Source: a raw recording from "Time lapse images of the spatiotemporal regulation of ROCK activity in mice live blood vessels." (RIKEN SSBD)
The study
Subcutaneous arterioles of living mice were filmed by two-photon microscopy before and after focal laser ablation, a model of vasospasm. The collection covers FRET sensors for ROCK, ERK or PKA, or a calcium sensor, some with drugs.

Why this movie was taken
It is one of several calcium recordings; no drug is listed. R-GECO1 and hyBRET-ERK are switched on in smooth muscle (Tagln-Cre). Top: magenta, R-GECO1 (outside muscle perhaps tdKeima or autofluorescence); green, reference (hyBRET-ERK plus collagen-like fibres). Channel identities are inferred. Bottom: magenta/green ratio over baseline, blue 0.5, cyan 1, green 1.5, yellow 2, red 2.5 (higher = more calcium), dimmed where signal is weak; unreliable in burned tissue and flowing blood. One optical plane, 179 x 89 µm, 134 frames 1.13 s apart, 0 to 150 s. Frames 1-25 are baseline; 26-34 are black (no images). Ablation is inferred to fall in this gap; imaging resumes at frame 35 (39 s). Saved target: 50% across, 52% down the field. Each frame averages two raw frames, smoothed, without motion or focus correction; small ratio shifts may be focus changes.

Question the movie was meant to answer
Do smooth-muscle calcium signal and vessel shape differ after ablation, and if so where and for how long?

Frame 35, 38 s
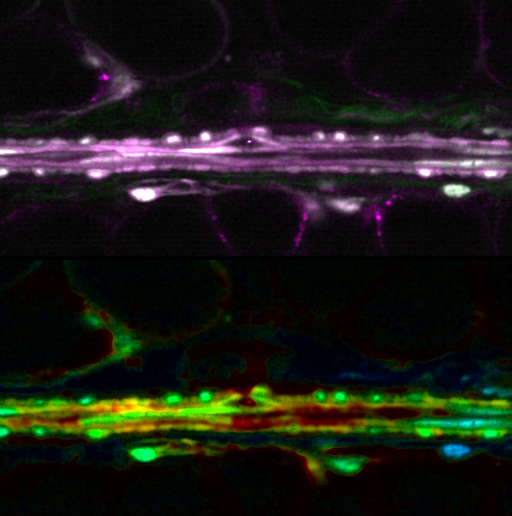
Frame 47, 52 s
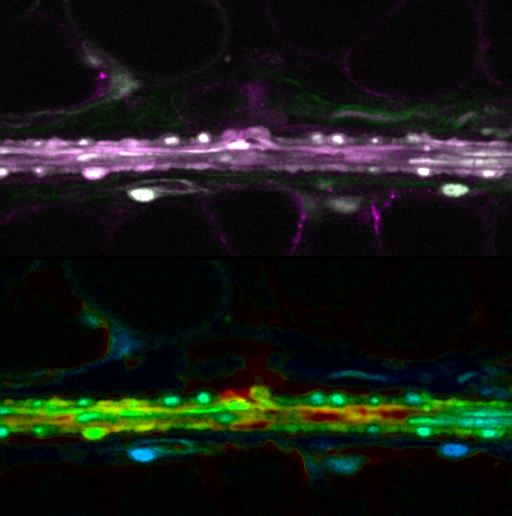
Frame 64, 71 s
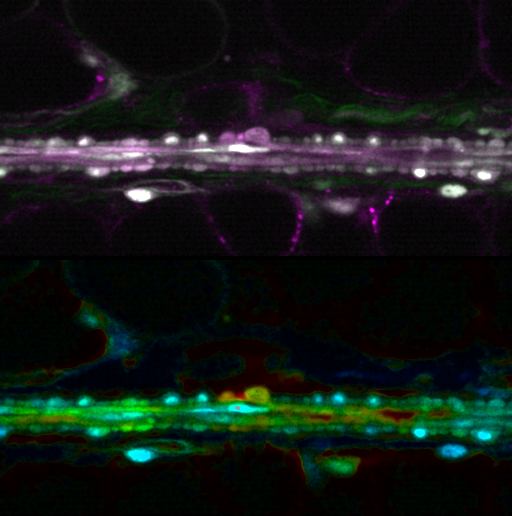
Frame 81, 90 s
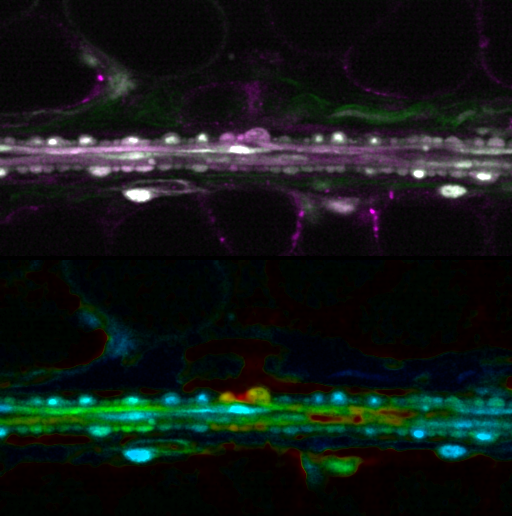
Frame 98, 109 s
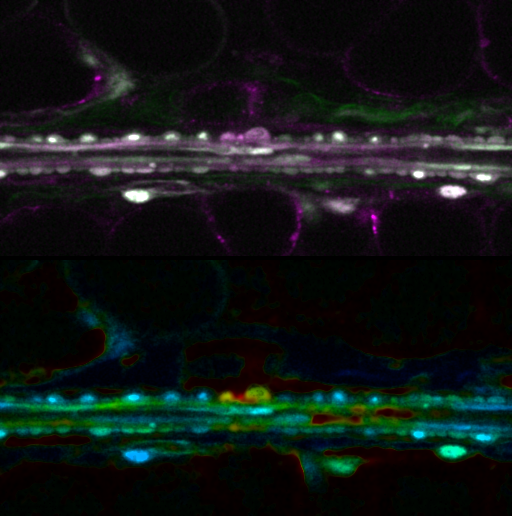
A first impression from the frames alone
Response and recovery are lopsided about a nearly central wound. The saved target is near mid-length, so simple conduction or diffusion in a uniform vessel should look roughly symmetric. At 38-55 s the left muscle and folds read high out to the edge, while the right end reads much lower. The right end later reopens first and passes its starting calibre; the left ends about a fifth narrower. The side with the smaller early calcium rise therefore recovers sooner and further. Flow-carried agonist, pressure differing across a partial block, or directional electrical coupling could cause this (inference; flow direction is unknown). A tilted vessel cut closer to its midplane at the right end is the main rival.

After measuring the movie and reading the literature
Vessel reopens lopsidedly; muscle calcium differs little
In one of three measurable wounded small arteries, one side of the wound reopened past its starting width while the other stayed about a fifth narrower, although the calcium signal in the muscle of the two sides differed only slightly and in a direction that depended on how it was measured.

Missing first: flow direction could not be settled, and pressure, depth and ROCK on each flank cannot be read from these movies. The cause is therefore untested.

What is seen. After the pause in which a mid-length spot was presumably ablated, both flanks are constricted to a similar degree, 62-67% of baseline outer width. Recovery is lopsided: the left ends at 79-80%, the right at 93% near the wound and 108% farther out, with lumen at 0.57-0.66 against 0.82-1.16 of baseline. A thin slit appears on both sides at about frames 90-95; the right then opens abruptly near frame 102 and widens toward the wound. This is 1 of 3 measurable vessels. In 6b both sides overshoot and in 8b both stay narrow, although both end slightly wider on the right; 1a could not be tracked.

Calcium. The strong left-right contrast in the colour map is not in the outer muscle. At frames 35-39 the upper wall has left/right 1.04 (0.98-1.10), left higher in 5 of 13 distance-matched pairs, and the far ends overlap. The dim right edge belongs to an inner longitudinal layer with bright elongated cells present before ablation; that layer is brightest just right of the wound. But the muscle is not exactly even. Absolute ratio is 9-13% higher on the left in the lower wall at all times (11 of 13 pairs) and 10% higher in the upper wall at frames 45-50, which favours the first reader. Normalising the lower wall to its own baseline reverses this, to about 20% lower on the left. The sign thus depends on the reference, and a small contribution of calcium stays open.

Could processing make it? Pair-averaging and smoothing cannot create a width difference lasting tens of frames. One optical plane could: the left lower-wall pattern returns poorly (0.64), but upper-wall nuclei return at 0.91 and 0.93 and most landmarks stay in focus. The ratio display, which mixes layers, did produce much of the apparent calcium asymmetry.

Flow. Faint lumen streaks lean down-right, meaning rightward flow if scanning runs from the top; late counts are nearly balanced and one control was biased. If right, the better-recovering side is downstream, against simple upstream distension.

Best reading (inference, about 45%): local load or calcium-independent tone, with segmental differences. The record is silent and the source paper was not found. The nearest paper opened shows calcium spreading without rectification in isolated artery; what remains new is one-sided calibre recovery in a single living vessel.

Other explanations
1. Upstream right side distended by dammed pressure: about 12%. For: abrupt opening from the right edge, overshoot. Against, weakly: lumen streaks lean down-right (baseline 58 v 26 and 44 v 15; controls 276 v 271 and 19 v 16), implying rightward flow if scanned from the top, so the right would be downstream. Scan direction is unrecorded; late-right counts are nearly balanced (50 v 44); another statistic was biased in a fat control.
2. Intrinsic segment differences in tone, damage or tethering: about 20%. For: no clear asymmetry in companions. Against: similar baseline calibre and early constriction.
3. Larger left calcium rise delays recovery (first reader): about 10%. For: absolute muscle ratio left higher by 4-13%. Against: lower-wall reversal after normalisation, far ends alike, and in 6b and 8b the right side has the higher early ratio (1.32-1.45 v 1.20-1.29; about 1.2 v 1.07) yet recovers no worse.
4. Tilt or depth change: about 12%. For: left lower-wall pattern match only 0.64; an off-centre chord mimics narrowing. Against: upper-wall nuclei pattern returns at 0.91 left and 0.93 right; three tissue landmarks 0.93-0.98, right collagen 0.79; no transverse muscle bands across the left lumen.
5. Directional electrical coupling: about 1%, untested.

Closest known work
PMC6169741 (opened at passages), nearest: in isolated rat mesenteric arteries smooth-muscle calcium spreads in either direction without rectification when potassium channels are blocked. Same: roughly bidirectional calcium. Differs: ex vivo, no wound, no calibre recovery. Left as new: one-sided calibre recovery in vivo with only small muscle-calcium differences, in one vessel.
PMC8339585 (opened at passages): a pressure step passively distends an arteriole before muscle contracts. Same: calibre can change by load. Differs: cannulated, no spasm.
PMC11406265 (opened at passages): laser injury of brain capillaries constricts the upstream transition zone over days. Same: focal laser injury with a remote effect. Differs: capillary target, time scale, brain.
PMC4188025 (abstract only): arteriolar calcium imaging in conscious mice; no injury in the abstract.

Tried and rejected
Column-wise edge trackers failed where adventitial cells touch the wall; replaced by window averages checked by overlay. The 1a tracker failed, as did parts of 6b and 8b at the edges; those values were not used. Lumen kymograph gave no flow direction. Autocorrelation and Radon skew were positive in lumens but also in a fat control. My first statement that calcium was 'even' rested on nine windows; the paired test showed it was too strong and it was narrowed. A last literature search was refused, so the search on downstream-first reopening is incomplete.

